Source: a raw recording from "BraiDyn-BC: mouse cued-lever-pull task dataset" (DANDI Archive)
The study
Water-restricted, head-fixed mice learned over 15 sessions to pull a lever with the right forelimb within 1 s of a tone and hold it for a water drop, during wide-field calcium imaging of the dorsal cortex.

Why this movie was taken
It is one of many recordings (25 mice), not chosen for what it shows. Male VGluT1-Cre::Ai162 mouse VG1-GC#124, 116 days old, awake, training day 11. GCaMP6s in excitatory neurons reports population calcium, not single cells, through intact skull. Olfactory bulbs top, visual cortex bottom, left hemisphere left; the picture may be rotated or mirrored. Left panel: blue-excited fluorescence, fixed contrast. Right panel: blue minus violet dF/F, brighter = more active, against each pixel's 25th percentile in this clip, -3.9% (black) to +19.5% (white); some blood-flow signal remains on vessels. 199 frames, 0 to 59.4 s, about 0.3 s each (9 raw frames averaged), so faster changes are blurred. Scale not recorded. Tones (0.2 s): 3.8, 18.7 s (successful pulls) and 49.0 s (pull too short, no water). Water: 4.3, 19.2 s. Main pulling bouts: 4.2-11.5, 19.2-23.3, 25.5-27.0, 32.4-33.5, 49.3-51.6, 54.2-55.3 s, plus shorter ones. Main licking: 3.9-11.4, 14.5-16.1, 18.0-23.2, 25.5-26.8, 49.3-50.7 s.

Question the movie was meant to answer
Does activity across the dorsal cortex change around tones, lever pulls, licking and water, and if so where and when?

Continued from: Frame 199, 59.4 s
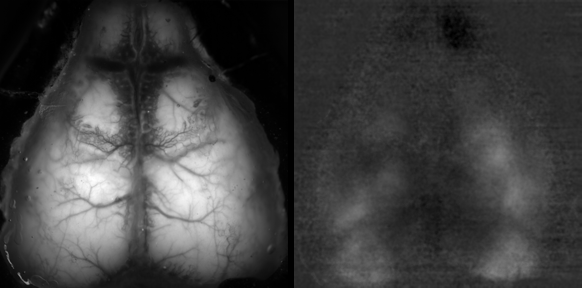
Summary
Excitatory neurons across the dorsal cortex form networks whose summed calcium rises and falls over about a second as movement, body feedback and arousal change. The cortex began active with a brief uncued pull (0.0 s) and settled by 1.5 s. Both rewarded pulls recruited sensorimotor cortex on both sides (4.5-4.8, 19.2-19.5 s), followed by a smaller sustained response, mainly in limb and posterior-medial somatosensory cortex, while pulling and licking continued. A short pull with unrewarded licking (15.0 s), uncued pulls (26.4, 33.0, 54.3, 57.6 s) and the unrewarded pull (49.5-51.6 s) engaged overlapping areas. Frontal activity often faded before somatosensory activity, consistent with feedback outlasting command.

Between bouts the cortex kept reorganising: midline areas, probably retrosplenial and sometimes medial frontal, rose as lateral cortex sank (28.8, 35.4, 40.2, 44.4 s). Very brief uncued pulls gave small responses (36.6, 40.8, 43.2 s) or, once, a very large one (45.3-45.9 s). The olfactory bulbs followed a partly separate rhythm, possibly sniffing. The recording ended with weak right forelimb-region and posterior visual residues (59.4 s).

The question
Yes for movement, no for a separate tone or water effect. Limb/trunk somatosensory and adjoining motor cortex rise on both sides within about 0.6 s of pulls (4.5, 33.0, 49.5, 54.3 s), and the response shrinks or ends with movement. Across two-second bins, sensorimotor and frontal signals follow the body-movement sensor closely (rank correlation about 0.9). Licking accompanies broad activity, including anterolateral frontal cortex (15.0 s), but usually overlaps pulling; at 18.0-18.3 s it came with a broad rise before tone and pull. A separate tone response is not shown: cortex was mostly low at 49.2 s, licking confounds 3.9 s, and the 18.7 s tone fell on activity already rising. Water is not needed for the burst (49.8-50.1 s), although its added effect cannot be isolated from two rewarded trials. The expected left bias is clearest after the very brief pull without licking at 40.8 s, with smaller leads at 20.4-21.0, 23.4-24.0 and 43.2 s, but several bursts are stronger on the right (4.8, 45.9, 58.2 s), and two other sessions of this mouse show no consistent left bias. Slow GCaMP6s, 0.3 s averaging and one minute of data limit causal and timing claims.

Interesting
1. Posterior midline cortex rises while somatosensory cortex sinks during lulls (28.8, 35.4, 44.4 s). This could be an internal network state of quiet wakefulness. I am moderately sure of the pattern but not of its cause: across all lull frames the two are almost uncorrelated, and both rise together in large bursts (45.0, 54.9 s). Pupil, face and body video, with full haemodynamic correction, would test it.

2. The olfactory bulbs fall at some pull bursts (19.5-19.8 s strongly, 49.8 s slightly) yet surge during the 54.2 s pull. Licking interrupting sniffing is an unlikely general cause, because the bulbs were at their strongest while licking continued (8.1-9.3 s), and in another session of this mouse they mostly rose with pulls. Confidence is low; recording respiration alongside pulls with and without licking would test this.

3. Posterior cortex, including visual areas, rose before the 45.1 s pull (44.7 s) and outlasted the burst (47.1 s), and visual patches persisted at 52.5 and 59.4 s. Arousal or movement-related input could contribute without a visual cue. The persistence is fairly clear, its cause uncertain. Pupil tracking, darkness and GCaMP-free control mice would help separate arousal, vision and blood flow.

